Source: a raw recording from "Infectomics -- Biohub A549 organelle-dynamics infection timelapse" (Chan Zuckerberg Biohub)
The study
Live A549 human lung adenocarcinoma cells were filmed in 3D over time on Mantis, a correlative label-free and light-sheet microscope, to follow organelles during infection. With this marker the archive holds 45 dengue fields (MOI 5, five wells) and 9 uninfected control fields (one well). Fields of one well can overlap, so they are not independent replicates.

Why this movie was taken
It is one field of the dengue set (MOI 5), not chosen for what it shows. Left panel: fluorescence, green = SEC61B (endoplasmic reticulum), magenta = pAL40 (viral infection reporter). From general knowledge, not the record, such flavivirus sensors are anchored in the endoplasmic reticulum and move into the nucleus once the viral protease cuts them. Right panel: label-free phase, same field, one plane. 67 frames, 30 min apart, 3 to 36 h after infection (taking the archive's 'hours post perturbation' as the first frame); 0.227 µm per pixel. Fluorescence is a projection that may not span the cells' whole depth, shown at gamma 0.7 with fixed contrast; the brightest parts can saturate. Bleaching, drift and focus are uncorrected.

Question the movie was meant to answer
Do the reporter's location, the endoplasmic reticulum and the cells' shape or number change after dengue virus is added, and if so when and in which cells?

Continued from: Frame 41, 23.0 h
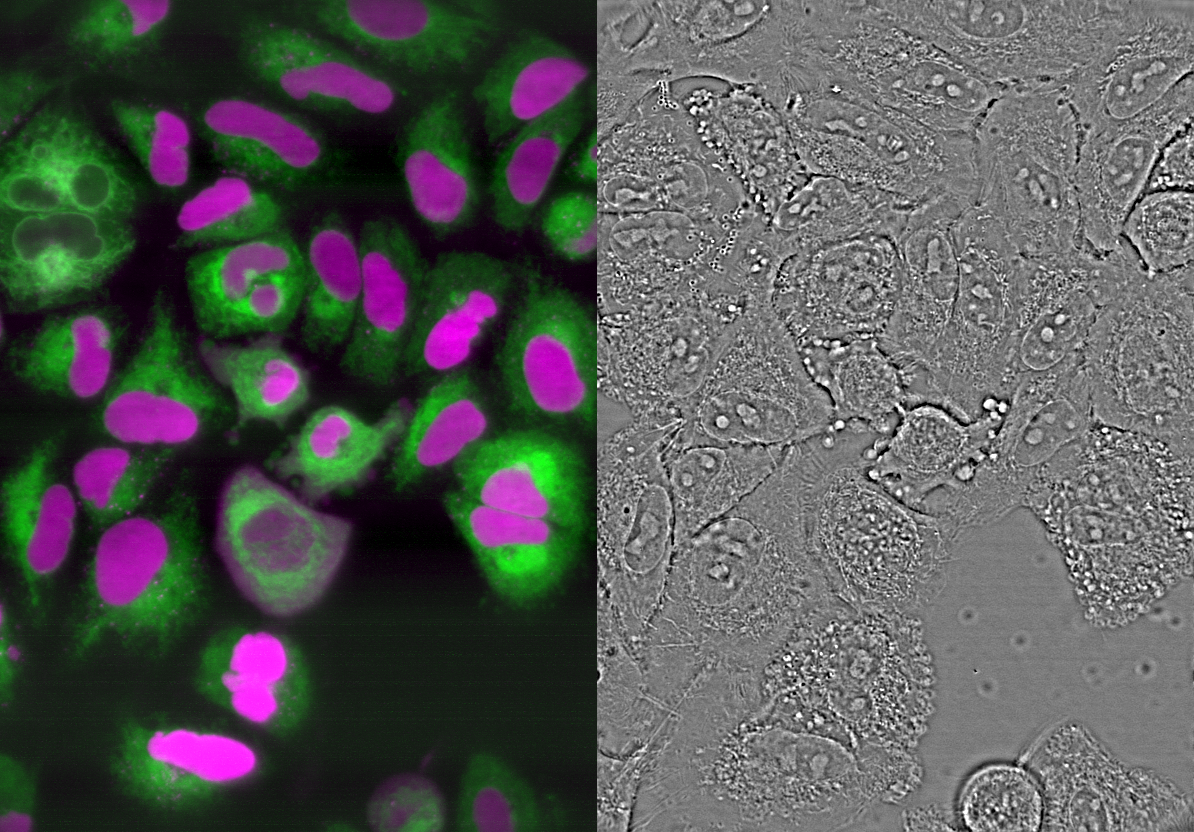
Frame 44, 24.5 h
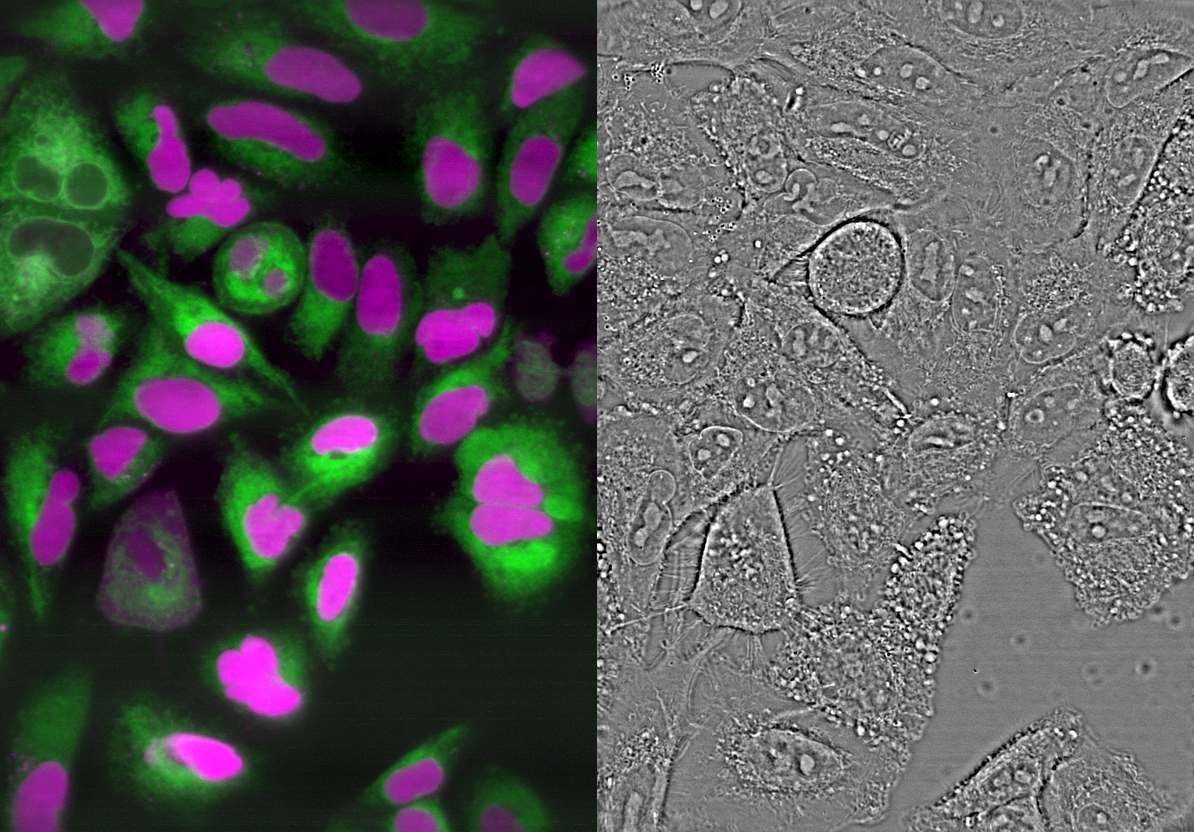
The lower leader completes division, confirming that its earlier loss of nuclear reporter was envelope breakdown. It contracts by 23.5 h, becomes two blebbing cells by 24.0 h, and by 24.5 h both daughters are spreading around strongly refilled nuclei, one of them lobed. Such refilling within about 30 min again suggests that daughters inherit a soluble, importable reporter pool. The upper leader's daughters likewise flatten and elongate.

The bottom-edge cell has split by 23.5 h. The oval-nucleus cell at the right edge rounds, releases its reporter and is dividing by 24.5 h. At lower left, a cell with a full nucleus at 24.0 h loses reporter confinement as it contracts onto retraction fibres, probably entering mitosis. The central multilobed cell becomes a ball with its ER-bounded lobes still visible, which suggests prophase, though detachment remains possible.

Above it, a nucleus, probably from the 22.5 h division, buds into several lobes by 24.0 h; abnormal mitotic exit or cytoskeletal force could explain this. The coarsely granular cells remain attached and undivided.

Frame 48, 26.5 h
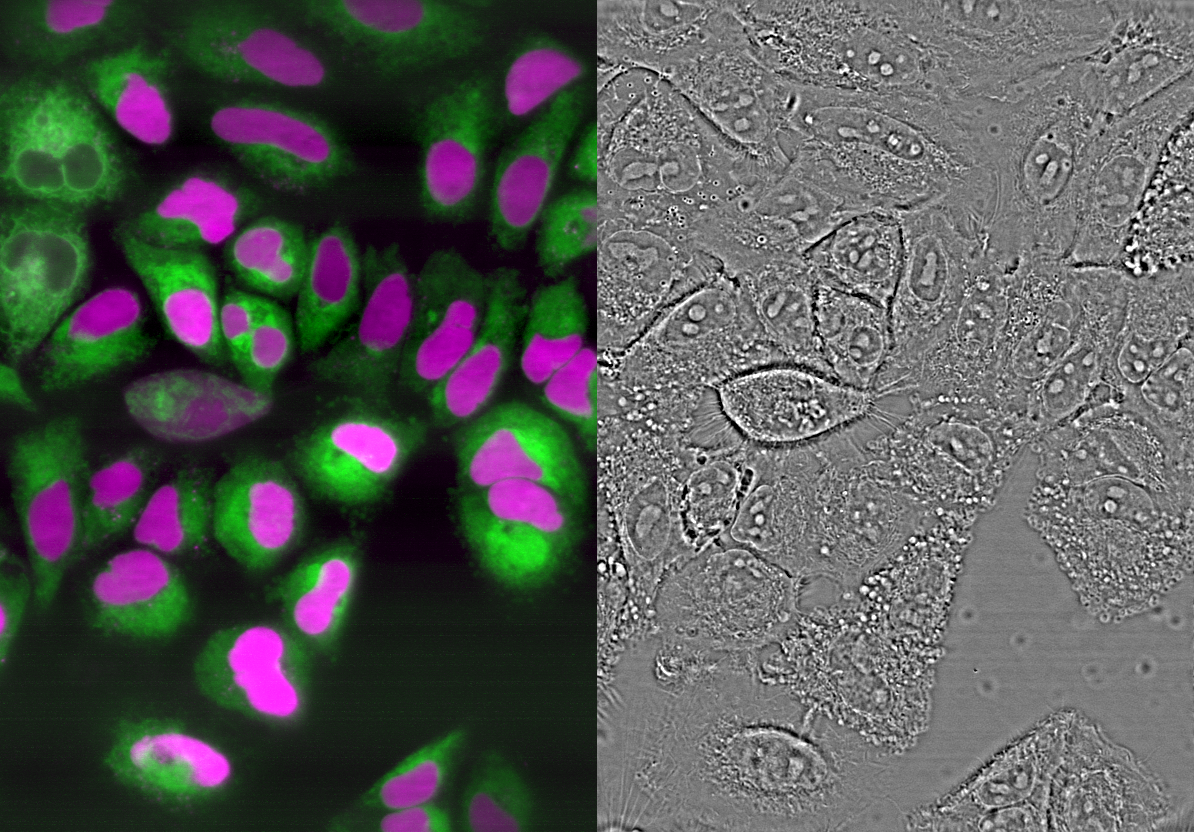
The central multilobed cell completes mitosis, so its rounding at 24.5 h was prophase rather than detachment. By 25.0 h its lobes are gone, reporter is diffuse around small dark areas, and phase shows a metaphase-like plate. By 25.5 h it is two cells, whose small irregular nuclei refill with reporter and expand into bilobed or paired nuclei by 26.5 h. The abnormal architecture thus recurs, as in its left-hand counterpart's daughters, but those nuclei stay dark, consistent with a larger importable reporter pool here.

The lower-left cell also divides by 25.0 h, and the right-edge division yields refilled nuclei. A cell left of centre keeps an oval, filled nucleus through 26.0 h, then contracts onto retraction fibres with reporter throughout its body by 26.5 h, probably entering mitosis.

The budded nucleus above becomes smoother, so that deformation was partly reversible. Coarsely granular cells remain attached, undivided and strongly nuclear, with no clear death.

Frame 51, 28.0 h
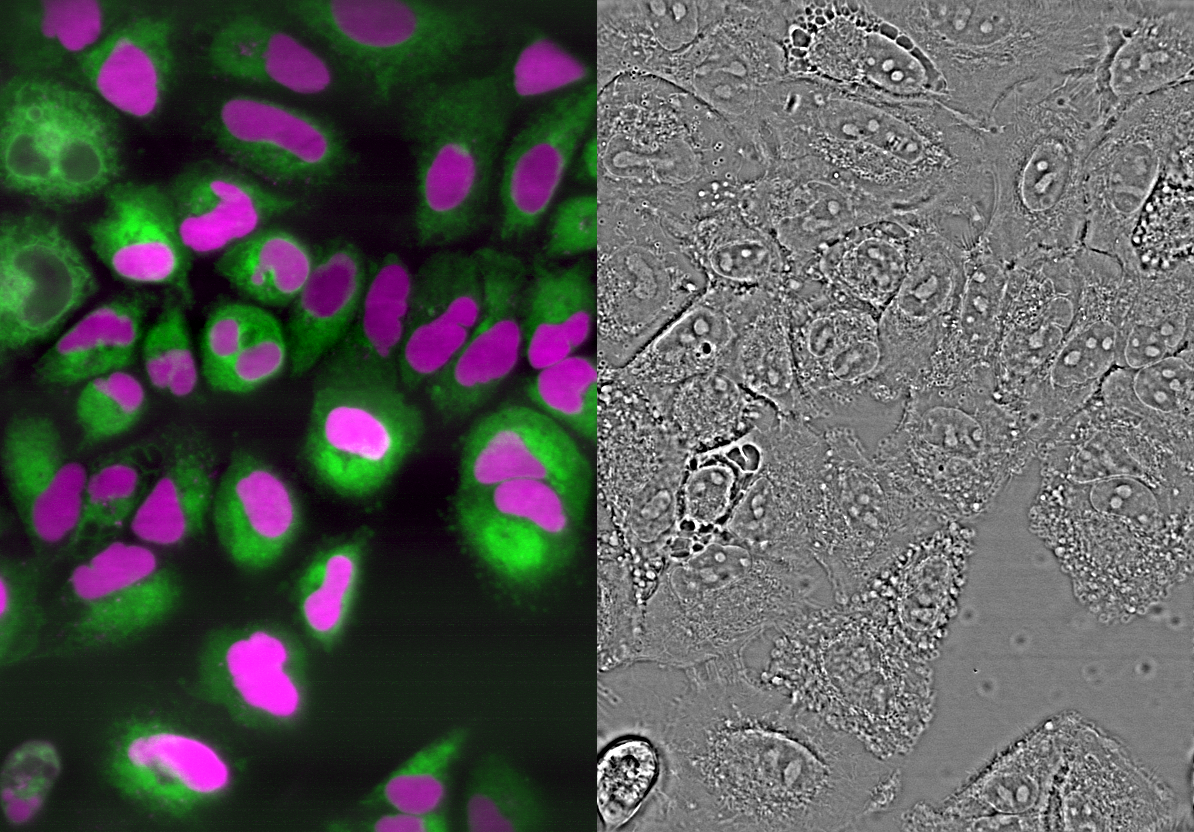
The new development is coarse vacuolation in two cells that still have reporter-filled nuclei. In the upper cell and one below and left of centre, large phase-outlined compartments, sparse at 26.5 h, enlarge along the margins by 28.0 h. SEC61B in the lower one is interrupted by dark voids. Swollen endosomes or macropinosomes, or dilated ER, would fit; ER-derived vacuoles have been reported in Zika infection, but SEC61B doesn't clearly line these. Both cells stay attached, so this may be stress or early injury, not established death.

The contracting cell left of centre completes mitosis: a ball at 27.0 h, two small cells by 27.5 h, and by 28.0 h spreading daughters with refilled nuclei, one bilobed. Division thus persists beside cell injury.

At the lower-left edge, a rounded cell appears by 27.0 h, blebs, then becomes a compact oval with patchy reporter and no clear nucleus. Death is plausible, but abnormal mitosis isn't excluded. The left multilobed cells' nuclei remain dark, and the coarsely granular cells stay undivided.

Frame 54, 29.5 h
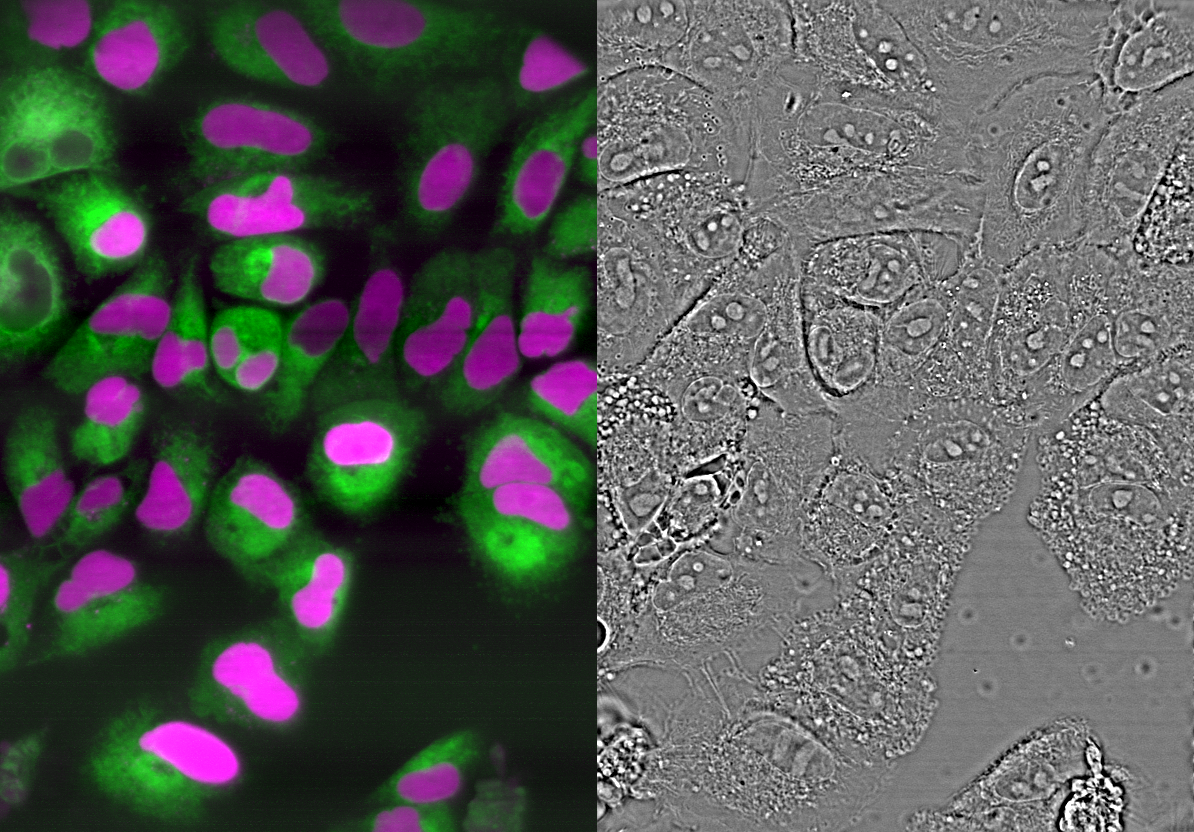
Two cells now collapse in a way that looks like death. At the lower-left edge, the compact oval that never yielded daughters breaks into a blebbed, granular mass between 29.0 and 29.5 h, with little fluorescence left, so death is now more likely than abnormal mitosis. At lower right, a cell still flat at 28.5 h becomes a blebbed, high-contrast mass by 29.0 h, with only faint, patchy SEC61B and no filled nucleus. Apoptosis fits, but some blebbing cells here proved to be dividing, so it needs following. Similar blebbed remains are conspicuous in a second dengue well and were not evident in the uninfected frames sampled. That makes infection a plausible cause without proving it for either cell.

Vacuolation subsides in one cell: the upper cell's large compartments shrink to one side by 28.5 h and are gone by 29.0 h, leaving a spread cell with a filled nucleus; the lower cell's flatten but persist. This favours transient macropinosomes or margin folds over lasting ER-derived vacuoles, but loss of visible vacuoles doesn't by itself show that the cell has recovered.

Most other cells keep filled nuclei and spread ER; the left multilobed nuclei stay dark.

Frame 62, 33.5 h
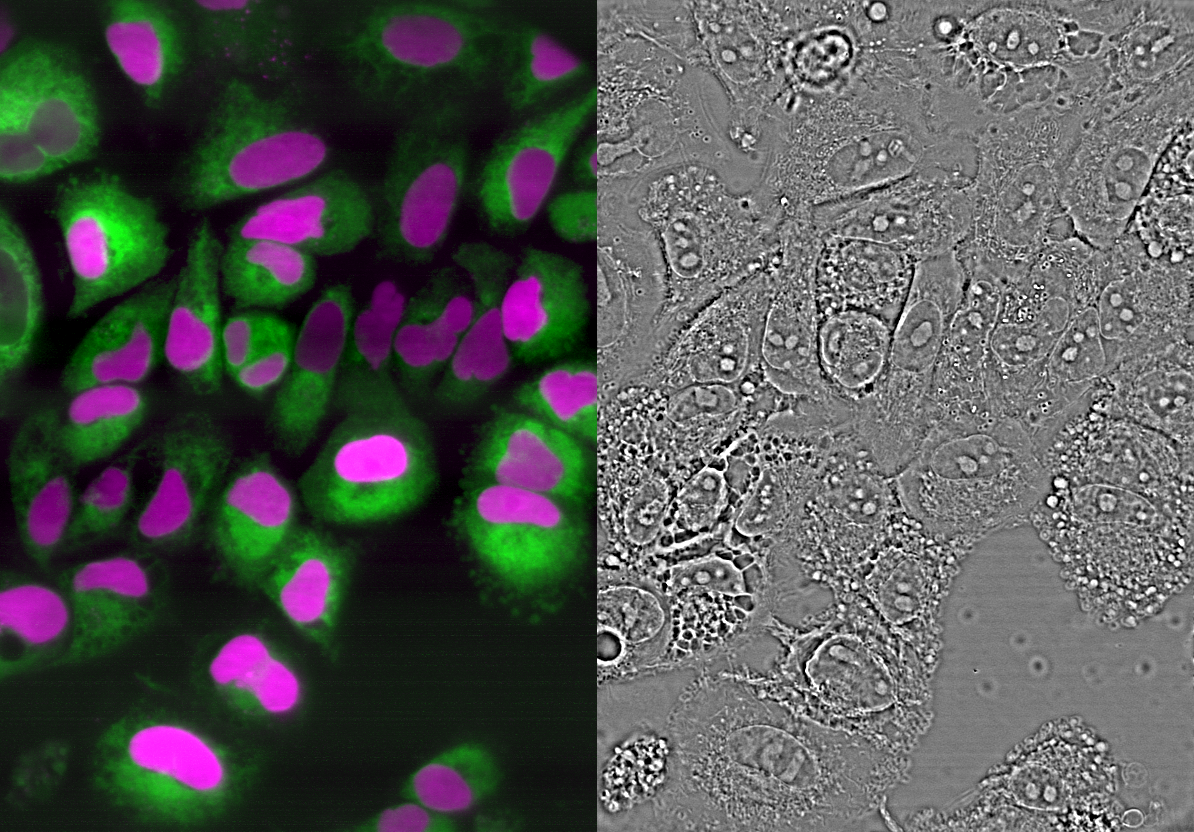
Injury is now more conspicuous than division: no clear mitosis appears in this interval, and coarse vacuoles spread to new cells. A second upper cell, beside the one that vacuolated at 27 to 28.5 h, fills with large compartments by 31.0 h, its SEC61B drawn into a net between them; they shrink toward its margins by 33.5 h. Vacuoles persist in the left-hand cluster, where by 33.0 h another cell is foamy with faint, patchy SEC61B.

The first vacuolated upper cell, whose compartments had cleared by 29.0 h, rounds and blebs at 32.0 h. Its reporter-filled nucleus dims and is gone by 33.0 h, leaving a refractile body with scant fluorescence. A third death is probable, so clearing of vacuoles had not meant recovery, though rounding above the imaged depth could mimic it. The deaths at both lower edges are confirmed: neither yields daughters.

A bottom daughter contracts around a filled, lobed nucleus, its fate open. In the SEC61B-rich cell at left, the ER cluster switches sides of the nucleus, favouring mobile organization.

The upper of the left multilobed daughters finally switches: its lobes' reporter nearly doubles and overtakes its ER at about 32 h. Late infection or a slowly filling small pool could explain the delay.

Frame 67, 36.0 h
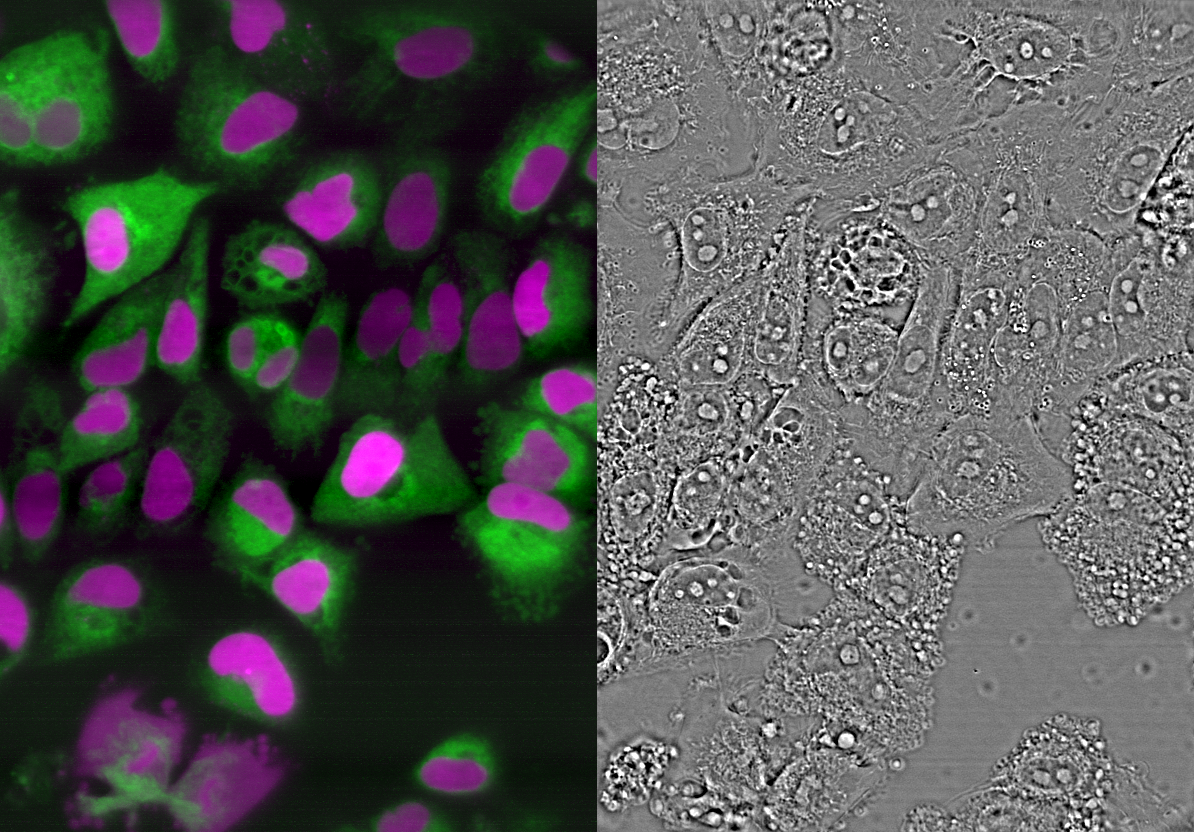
One of the strongest reporter-positive cells, the lower of the two bottom daughters, enters division as the movie ends, about 27 h after its own birth at 8.5 h. Strong apparent infection has therefore not removed it from the cycle. Its nucleus stays filled through 35.0 h; by 35.5 h the cell is a ball on retraction fibres with reporter released throughout, and by 36.0 h it is two blebbing bodies joined by SEC61B-rich material. Cytokinesis fits, but nuclei haven't clearly refilled, so abnormal division or death remains possible. Its sister, which had contracted, re-spreads by 34.5 h.

Injury advances separately in the upper daughter of the central multilobed cell: from 34.5 h round voids multiply until SEC61B forms a honeycomb around them and the nucleus looks compressed. ER-derived vacuoles are plausible here, although ER squeezed between swollen endosomes would look alike. Vacuoles subside in a lower-left cell.

The SEC61B-rich left cell's ER cluster disperses. In the upper left multilobed daughter, nuclear reporter reaches about three times its ER level, so this lineage has switched too. Most reporter-expressing cells end attached with filled nuclei, whereas nuclei in uninfected fields remain dark at 36 h, which ties the relocation to infection.

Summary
Dengue translates its polyprotein at the ER, so an ER-anchored sensor can report viral protease activity by moving into the nucleus. At 3 h most nuclei were darker than their reporter-filled cytoplasm. Three cells brightened from about 7.5 h, their cytoplasmic reporter fading by 9 h, and by 13.5 h nearly all reporter-expressing cells had predominantly nuclear signal. In three uninfected fields, all from one well, reporter stayed with the ER and nuclei stayed dark to 36 h.

Apparent infection did not stop the cell cycle. Reporter-positive cells rounded, released reporter as their envelopes broke down, and refilled both daughters' nuclei, among them the three leaders (12–13 h and 22–24.5 h). Division was sparse after 28 h, but a strongly positive cell born at 8.5 h was dividing or failing to divide at 35.5–36 h.

SEC61B-marked ER stayed spread in most cells, although juxtanuclear clusters that dented nuclei formed and dispersed from 18 h. Coarse granularity appeared from 18–19 h and large vacuoles from 27–28 h. Two cells died around 29–29.5 h, and a third, whose vacuoles had cleared, probably by 33 h; most others stayed attached.

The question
The movie, read with the controls, answers partly. Reporter location changes clearly: the 3.0 and 10.5 h frames bracket the onset, and by 18.0 h nuclear signal dominates. The pixel correlation of reporter with SEC61B falls from 0.75 at 3 h to 0.25 at 10.5 h and zero at 13.5 h; two other dengue wells behave alike, while uninfected fields stay at 0.75–0.79 at 13.5 h. The relocation therefore depends on infection, though viral cleavage itself is not shown, and altered nuclear pores, reported in dengue infection [PMC7354628], could contribute. The SEC61B-rich multilobed cells switched late: the central one by 14.5–16.5 h, the upper left daughter only after about 32 h. The ER reorganizes locally and often reversibly (18.0 h), with a honeycombed cell at 36.0 h, but shows no general collapse. Cells round mainly to divide; division raises the number, while migration across the field edges prevents a reliable count. Vacuoles and blebbed remains also appear in another dengue well and were not evident in the control frames sampled, but with one control well and no death count their link to dengue is likely rather than proven.

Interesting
First, reporter behaviour through mitosis changes. The bottom cell's daughters formed dark nuclei at 8.5 h, as uninfected daughters do, whereas later daughters refilled within about 30 min. A soluble cleaved pool, inherited by both daughters, would explain this; I am confident of the pattern and fairly confident of its viral cause. A protease-dead sensor and a protease inhibitor would test it.

Second, ER clusters indented the leaders' nuclei at 18 h, then one dispersed and the other's dent relaxed before division. Uninfected cells also carry bright juxtanuclear ER in kidney-shaped nuclei, so these need not be replication compartments. Centrosome labelling with staining for double-stranded RNA or NS3 would discriminate.

Third, vacuoles came and went in several cells; one cell cleared them by 29 h yet collapsed at 32 h, and another ended as an SEC61B honeycomb. The granular right-hand pair, daughters of a leader, was not seen to divide again. Swollen endosomes, dilated ER and lipid droplets are candidates. The changes are clear, their identity is not. Dextran uptake, LAMP1, an ER-lumen marker and lipid dye would help, in infected and control cells.

